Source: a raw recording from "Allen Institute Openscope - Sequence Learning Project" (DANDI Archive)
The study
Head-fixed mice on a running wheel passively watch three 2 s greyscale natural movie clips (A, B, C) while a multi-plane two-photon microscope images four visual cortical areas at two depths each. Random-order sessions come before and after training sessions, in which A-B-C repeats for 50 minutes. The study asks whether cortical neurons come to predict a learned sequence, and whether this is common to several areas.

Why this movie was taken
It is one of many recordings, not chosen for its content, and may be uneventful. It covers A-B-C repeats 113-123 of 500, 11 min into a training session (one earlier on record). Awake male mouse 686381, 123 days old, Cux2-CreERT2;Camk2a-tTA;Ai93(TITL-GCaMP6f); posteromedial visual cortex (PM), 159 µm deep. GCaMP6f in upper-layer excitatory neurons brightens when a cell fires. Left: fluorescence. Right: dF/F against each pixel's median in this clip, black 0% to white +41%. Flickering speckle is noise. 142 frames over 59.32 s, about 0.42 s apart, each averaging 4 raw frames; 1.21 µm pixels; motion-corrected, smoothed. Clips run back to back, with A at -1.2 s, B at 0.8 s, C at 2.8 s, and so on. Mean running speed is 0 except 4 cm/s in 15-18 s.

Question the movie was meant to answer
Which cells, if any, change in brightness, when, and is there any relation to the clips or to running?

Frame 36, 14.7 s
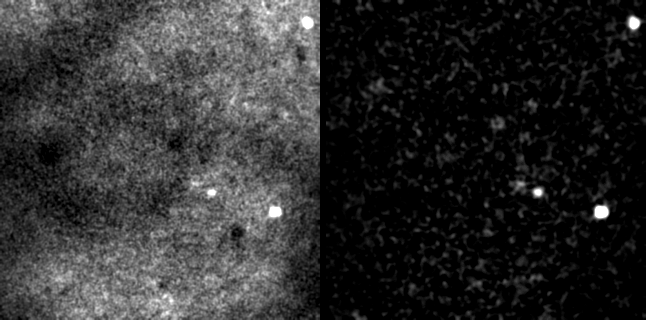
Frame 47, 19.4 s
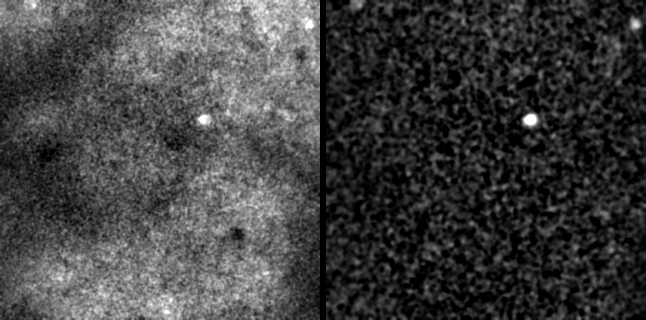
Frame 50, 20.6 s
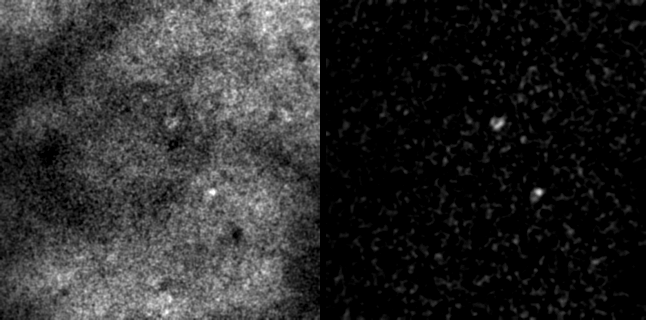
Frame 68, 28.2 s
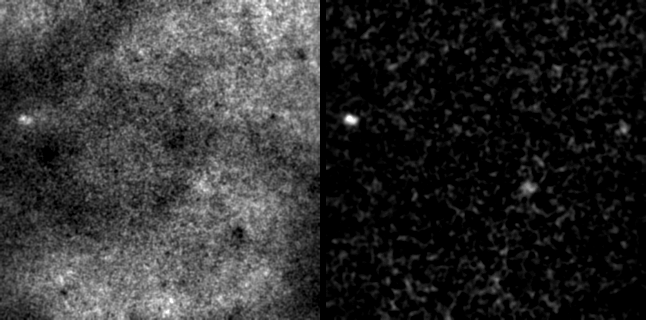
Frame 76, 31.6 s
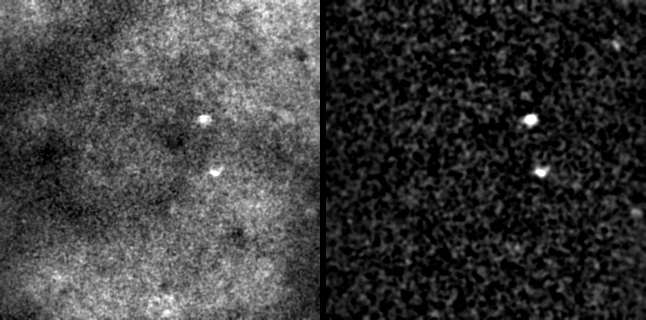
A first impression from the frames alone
The same small constellation of sites appears at the end of B at 14.7 and 38.7 s, once before running and once at rest. The close-ups at 14.7 and 38.7 s, both about 0.1 s before C, show weak to bright spots at four matching places: a pair below the centre, the vessel-side patch, and faintly the C-opening site. The notes treated 14.7 s as unusual and possibly arousal-linked, and did not describe 38.7 s. One of the pair is also raised at 2.5, 20.6 and 56.0-57.2 s. The local part of the 14.7 s group therefore probably belongs to late B and is recruited on only some repeats. Only the lower-right and upper-right-corner cells remain candidates for an arousal effect. Infrequent joint recruitment could reflect a shared gain or a small recurrent ensemble, but two matching frames cannot separate these from independent late-B tuning.

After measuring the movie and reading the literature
Four spots mark one movie clip's ending
Four nearby spots in one mouse's visual cortex each tend to brighten near the end of the same two-second clip and still did so in recordings 9 and 14 days later; they light up together somewhat more often than independent timing predicts, which one pair that varies together is enough to explain.

First, what is not established. The needed pupil and full-rate tests, and any recording of this field before training, were unavailable; the running-by-site test was not run. All counts come from four sites in one mouse, in movies that average four raw frames into 0.42 s bins. Averaging can merge successive events, so the sites share a half-second or so, not necessarily an instant. It cannot by itself create clip-locked responses at the same places in three sessions.

The four spots are real. At 14.7 s they rise 22, 40, 17 and 14%, and at 38.7 s 18, 23, 10 and 19%, with the vessel-side patch marginal in the second (control 99th percentile 8.7%). The same set, spread over adjacent frames, appears at 2.5-2.9 and 20.6-21.0 s. Shifts of at most 0.25 px argue against motion.

All four are late-B tuned here and nine days later, one weakly then. Fourteen days later, in random order, three are tuned to B's end and the fourth falls short (p=0.058). The clearest result is a relabelling: the 'C-opening' site responds at 7 of 8 B-ends, at 0 of 5 C-onsets not following B, and at 0 of 16 other transitions. A fixed sequence cannot separate B's end from C's start; the random session can. A learned expectation triggered by B remains possible, because training came first.

Is it an ensemble? In this movie alone, coincidences do not exceed shuffled repeats (p=0.15-0.57). Over three movies they do: 9 of 28 repeats against 5.2 at 6% (p=0.004), 6 against 2.8 at 8% (p=0.015), 3 against 1.3 at 10% (p=0.12). When the left lower site and the vessel-side patch are kept paired, the excess is no longer significant (p=0.11-0.31). That pair co-varies in three of three movies (pooled 0.61, p=0.0002); the other five pairs do not reliably. Two co-tuned A-onset cells co-vary as strongly, so shared variability of co-tuned cells suffices, as known in V1 and higher areas (PMC13012721). The cause is untested.

Running is not required, since most events here occur at rest. In one later movie, five running repeats exceed five still ones for the right lower site (33 vs 5%) and the relabelled site (31 vs 11%), with no detectable change in the other two; the random session, with two running repeats, is not significant. This is exploratory.

The nearest opened work is PMC8397750: sparse movie episodes of fixed timing and variable gain in V1. What remains new is a small PM case and the relabelling.

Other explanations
A. Small recurrent ensemble of all four. For: pooled coincidence excess. Against: 1 of 6 pairs co-varies; P1-P2 0.11, P2-V 0.03, P1-Cc -0.04, V-Cc 0.06; excess not significant once P1-V is kept. About 10%; connectivity untested.
B. One gain shared by all four. For: pooled excess; summed peak P1+P2+V variance in the main movie p=0.019. Against: window means pooled p=0.11; P2 and Cc rise with running without detectable change in P1 or V; P2-Cc is -0.48 in the main movie, 0.83 and 0.69 in the others, and about 0 once running is removed. About 12%. Pupil needed, not available.
C. Motion, focus, flicker or averaging. Shifts small, control-ROI pair correlations about 0, clip locking returns in other sessions. Four-frame averaging can make events within 0.42 s look simultaneous: the 14.7 and 38.7 s frames lie at the B-C boundary, so 'same instant' is not established; locking within the second is. Under 3% for the whole pattern.
D. Bin sampling drives the correlations. Phase-corrected P1-V 0.76 (p<0.001), P2-V 0.45 (p=0.054), P2-Cc 0.50 (p=0.031): P1-V does not depend on it, the others are unclear.
E. Learned prediction of C. Cc fires at B's end with grey next (3 of 3) and never at 5 C-onsets not after B, so C is not needed. But the random session follows three training sessions; a learned expectation triggered by B would look the same. No pre-training movie of this field was available. About 10%.

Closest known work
Nearest: PMC8397750 (opened, passages): V1 neurons answer a repeated natural movie in sparse episodes fixed in time, variable in gain across weeks, partly shared between neurons. Same: fixed late-B episodes, variable recruitment, seen again at 9 and 14 days. Left as new: the case in PM with short clips, and the use of random order to reassign Cc from C's opening to B's end.
PMC13012721 (opened, passages): tuning similarity is the strongest factor for noise correlation in V1 and higher areas, including PM. Same: P1-V; co-tuned N-W 0.76 and 0.72.
PMC8967903 (opened, passages): running tuning in PM is mixed, on average negative. Same: mixed response.
PMC5289925 (opened, passages): cell-specific locomotion modulation in V1, stable over 14 days.
PMC13082715 (opened, passages): running changes stimulus-specific responses in about 35% of cells at p=0.01.
PMC8397766 (opened, passages): V1 movie responses drift over weeks, gaining and losing peaks.
PMC10849505 (search abstract only): sequence-learning prediction signals in V1.

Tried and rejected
First P1 coordinate (198,188) mixed in late-C site X; corrected. Per-frame z-scores in the dF/F panel discarded because dark frames clip to zero. First annulus could contain active cells (Cc read -6 while the centre cell fired); redone. A check's phase-corrected ensemble p=0.0004 (and P1-V p) permuted already residualised values, so biased; pairs redone properly, the four-site version not redone.
Results against my reading: pooled coincidence above chance; rec_16015070 alone 3/10 vs 0.94 at 8%, p=0.021; summed peak P1+P2+V variance p=0.019 in the main movie; P2 weak in random order; P1 weak in rec_16015070; Cc misses 1 of 8 B-ends; P2-Cc changes sign between movies; running effect not significant in rec_16015086.
Thresholds, windows and the running test were chosen after viewing amplitudes; running data are 3 s means. Lower-right cell: 4 of 4 frames above 15% in rec_16015070 at 11-24 cm/s; in rec_16015086 5 of 8 at 13-38 cm/s, 3 at 0-5. The upper-right-corner cell falls outside or at the edge of the other fields.

